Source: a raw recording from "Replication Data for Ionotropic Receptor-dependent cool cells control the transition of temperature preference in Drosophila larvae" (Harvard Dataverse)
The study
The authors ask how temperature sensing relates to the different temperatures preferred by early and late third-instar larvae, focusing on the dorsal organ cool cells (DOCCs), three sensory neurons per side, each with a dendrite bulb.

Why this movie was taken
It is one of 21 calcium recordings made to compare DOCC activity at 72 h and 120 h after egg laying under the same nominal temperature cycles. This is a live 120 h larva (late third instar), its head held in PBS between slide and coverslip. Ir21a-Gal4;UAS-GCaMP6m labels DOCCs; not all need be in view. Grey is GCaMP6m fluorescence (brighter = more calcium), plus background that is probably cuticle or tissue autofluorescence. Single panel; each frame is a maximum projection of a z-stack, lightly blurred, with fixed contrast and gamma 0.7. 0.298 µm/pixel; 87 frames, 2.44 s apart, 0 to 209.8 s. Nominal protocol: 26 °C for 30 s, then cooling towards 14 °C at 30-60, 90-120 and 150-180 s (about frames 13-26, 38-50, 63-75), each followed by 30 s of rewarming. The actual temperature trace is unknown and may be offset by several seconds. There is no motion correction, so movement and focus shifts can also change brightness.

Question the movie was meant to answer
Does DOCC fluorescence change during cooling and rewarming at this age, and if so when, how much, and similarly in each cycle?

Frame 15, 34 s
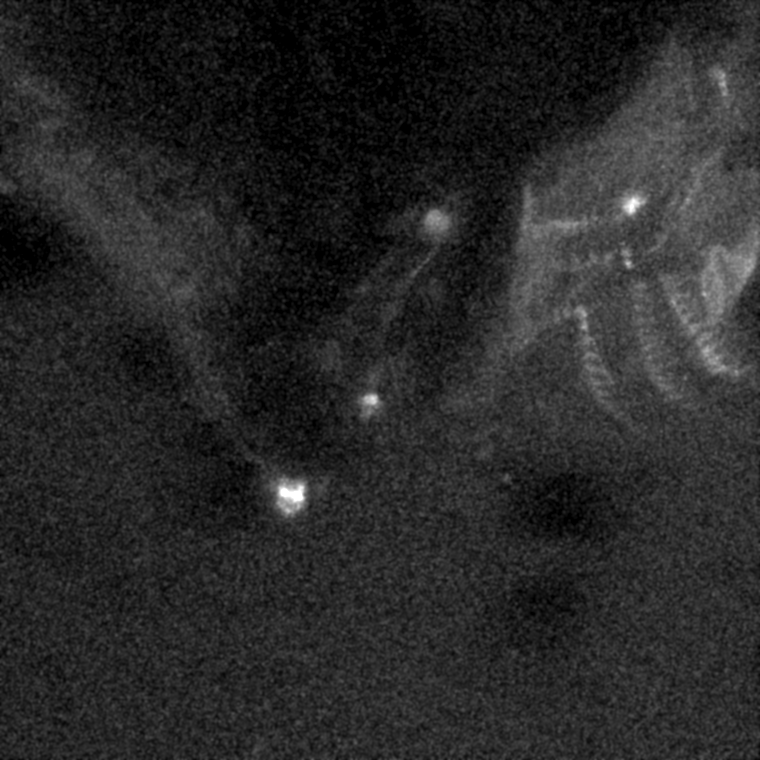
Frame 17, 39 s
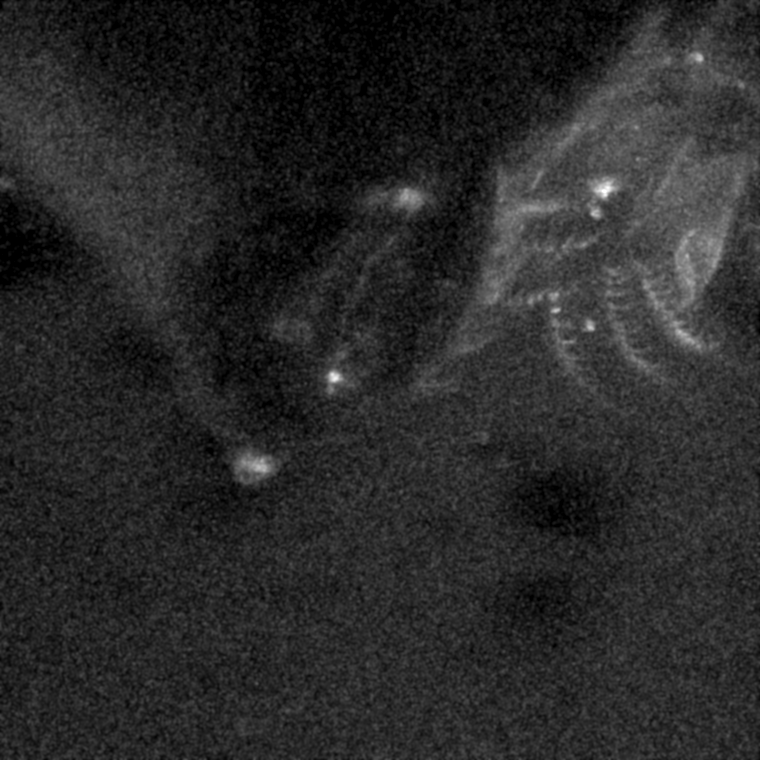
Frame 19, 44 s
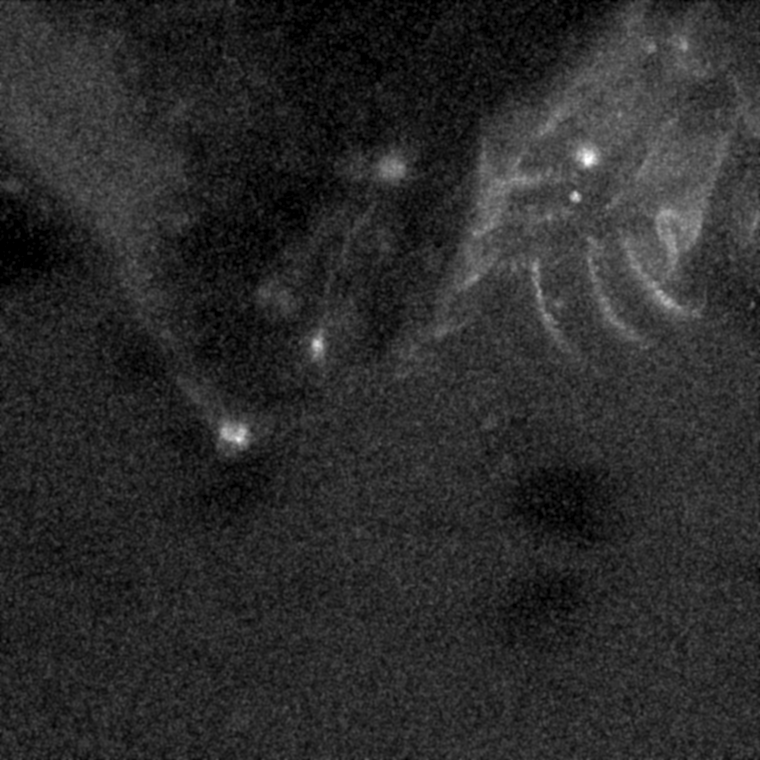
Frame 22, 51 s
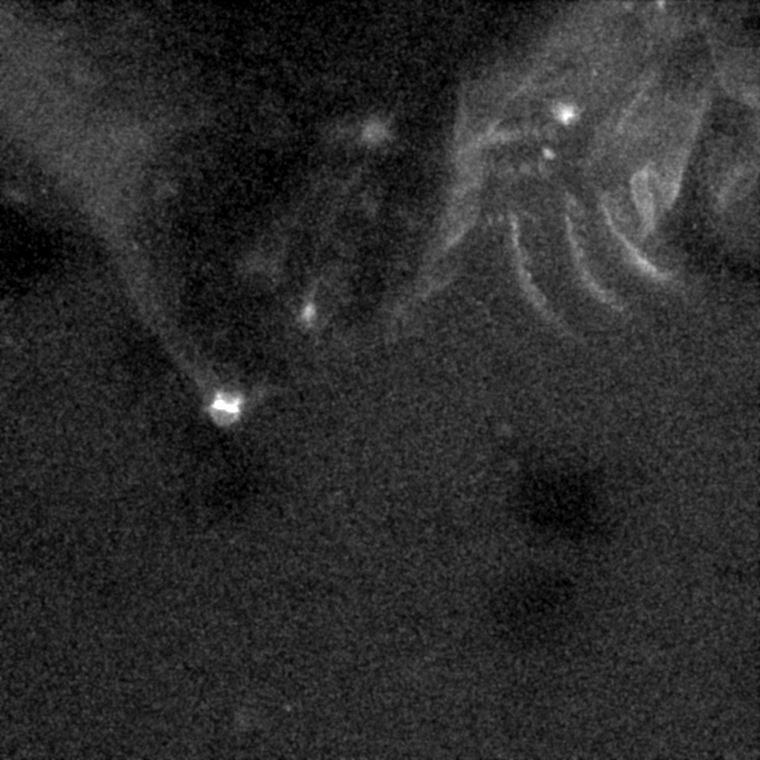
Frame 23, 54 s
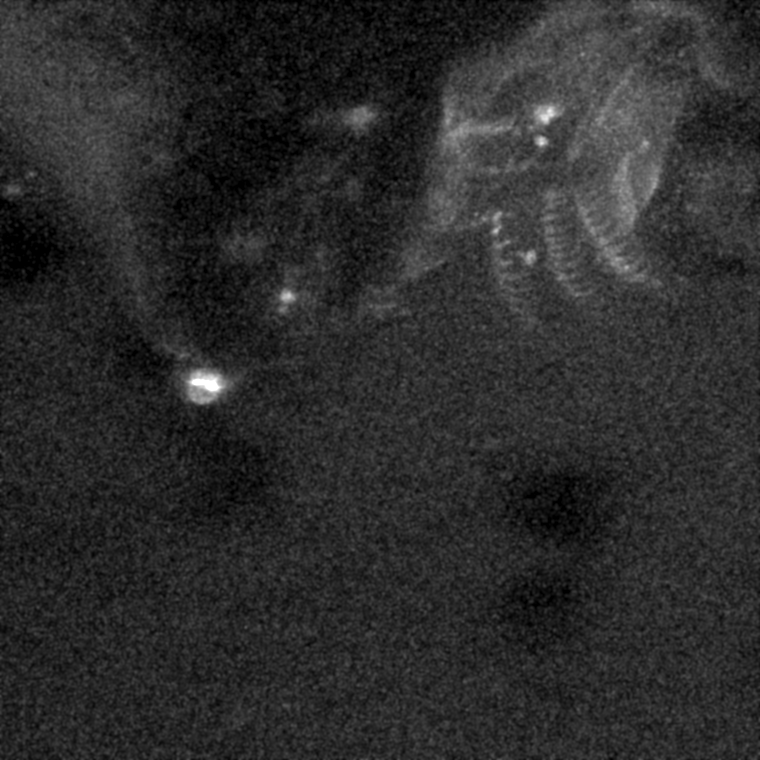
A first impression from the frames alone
The head retracts and re-advances with each nominal thermal cycle, almost like a slow readout of temperature. Seen: in each nominal cooling the tip, soma and bulb shift backward and sideways together. They reach their furthest point near the end of cooling (about 66, 112-120 and 173-178 s) and advance again in rewarming, while the dark patches in the medium barely move. The first retraction is gradual over about 30 s; the second and third are mostly done in one or two frames (95-100 and 159-166 s). Soma-to-bulb and bulb-to-tip spacing stay nearly constant, so the front of the head moves as a unit. Inference: this could be a cold-evoked withdrawal, cold acting directly on muscle tone or tissue, or pressure and thermal drift in the mount. The faster later retractions could reflect sensitisation or slack in the mount.

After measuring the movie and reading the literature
Held larva shifts its head with each cooling
In this fly larva held under a coverslip, the front of the head shifted by 50 to 73 micrometres, backwards and sideways, in three of three cooling periods and came at least partly back on rewarming, but without a dead or paralysed control the recording cannot tell an active withdrawal from the mount squeezing the animal.

The deciding test, a dead or paralysed larva in the same mount, is not among these files. What follows is firm about the movement and cautious about its cause.

This larva, nominally immobilised, shifts its head in three of three cooling periods: 73, 64 and 50 µm, with returns of 39, 54 and 55 µm. The cold-phase shift is 3 to 5 times the same measurement made a quarter cycle off, and its direction repeats. The cool-cell body stays 91.5 ± 0.9 µm from the tip, so the front moves as one piece. The first movement is gradual, the later two abrupt: 24-25 µm in single frames, with one frame streaked as the head crossed during the stack.

Three details need correcting. The path is a diagonal swing, not pure retraction. Its time course is step, plateau and slower return rather than a temperature readout. And the dark patches used as reference are not still: they shift 2.5-5 µm with the cycle and jump by about 4-5 pixels at two of three head onsets, although hardly at all during the two largest head steps.

Every sister recording (5 of 5, both ages) shows displacement in the first cooling, but only 2 of 5 show a sizeable same-direction shift in all three, and only 9 of 15 sister cycles exceed the quarter-cycle value. Two animals fade to almost nothing. That does not separate habituation from weaker later cooling, since cool-cell peak brightness also falls in all five. Nothing supports sensitisation.

Two explanations remain close. An active cold-evoked movement is slightly favoured, about 50%, because the head moves far more than the debris and abruptly. Squeezing or tilting by the cooler, placed on the slide covering the larva, is about 38%, because the mount demonstrably moves at onset. Bulb fluorescence rises one to two frames before the head in three of three cycles here, but it appears together with soma and ridges, as a focus change would produce, and the sisters show no consistent order.

The paper text searched does not report this; it mentions only focus drift. The nearest known result is cold-evoked mouth-hook retraction during repeated ramps to 10 °C (PMC12165694), with larger head sweeps on mild cooling in crawling larvae next (PMC3156121). Only the displacement trace under confinement at nominal 14 °C is left as new. The maximum projection can blur or add structures but cannot make the head travel past patches in the same image. The practical point: intensity traces from this movie carry a stimulus-locked movement.

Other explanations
1. Thermal squeezing, flexing or tilt of the mount acting on a soft body (about 38%). For: the cooler sits on the slide covering the larva; patches move with the cycle and start with or before the head, with steps at two of three onsets; roll or focus changes; stick-slip could give sudden steps and the incomplete first return. Against: the largest head steps have almost no patch step; sister animals move in different directions. Not excluded, because pressure can move a body without moving debris equally.
2. Direct cold effect on muscle tone or body pressure without sensing (about 10%). For: phase locked. Against: abrupt steps. Not separable here.
3. Chance struggling (about 2% in this movie). For: several sisters move outside cooling and 6/15 cycles do not beat the null. Against: 3/3 here, 3-5 times the shifted-window value.
4. Whole-field stage or scan drift: rejected as the cause of the large shift, since head and patches move differently. A drift of up to 5 µm is present.
5. Sensitisation: unsupported. Net displacement falls 73, 64, 50 µm here, and faster later onset could be slack in the mount.

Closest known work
Nearest: PMC12165694 (passages opened). Third-instar larvae given repeated cold ramps (10 °C for this measurement) during calcium imaging retract the mouth hooks; silencing class III neurons delays it. Same: repeated cold-evoked head withdrawal during imaging. Differs: colder, class III neurons, latency rather than a displacement trace, no sideways swing seen in the passages.
PMC3156121 (passages opened): more turns and larger first head sweeps on cooling near 20 °C; asymmetric anterior contraction imaged at 14-16 °C. Same: sideways head motion in mild cold. Differs: freely crawling larvae, slow small ramps.
PMC6306221 (passages opened): head-and-tail contraction to a local 10 °C probe.
PMC9904763 (passages opened): class III recordings at 20, 15, 10 °C; 10 °C gives strong contraction in only about 30% of wild-type larvae.
PMC10641456 (passages opened): DOCC imaging; immobilising larger larvae is difficult, analysis guarded against movement artefacts.
PMC11459462 (passages opened): later DOCC imaging by the same group; nothing on displacement in passages returned.
Left as new: only a displacement trace of a confined larva at nominal 26-14 °C.

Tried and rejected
Measurements against an active response: patch steps of 4.7 and 4.0 px at two of three onsets; patches leading the head; 6 of 15 sister cycles at or below the quarter-cycle null; pre-cooling motion in o3, o5, o6 and drift here; displacement before DOCC rise in 8 of 15 sister cycles (crude intensity measure); joint appearance of bulb, soma and ridges; directions inconsistent in o2 and o5.
My earlier statement that patches move only 0-2 px during head steps was wrong for two onsets and is corrected. My use of fading as evidence against the mount is withdrawn, since DOCC peaks fall in 5 of 5 sisters (e.g. o2 203/178/160, o4 224/184/163).
Projection: each frame is a maximum projection of a stack taken over about 2.4 s. It can blur fast motion (frame 67) and make ridges appear by focus change, but it cannot create a 50-73 µm shift of the tip relative to patches in the same frame; a tilt could contribute to apparent lateral shift. No averaging or excerpting across time is involved.
Spliced frames rejected: intermediate positions and streaking. Body deformation rejected: soma-tip constant to 1%. The pale box in o2 drifts about 40 px and was useless as a reference. First trackers for o3 and o5 slipped and were replaced and checked on overlays; o5 is least secure because the organ leaves the frame.

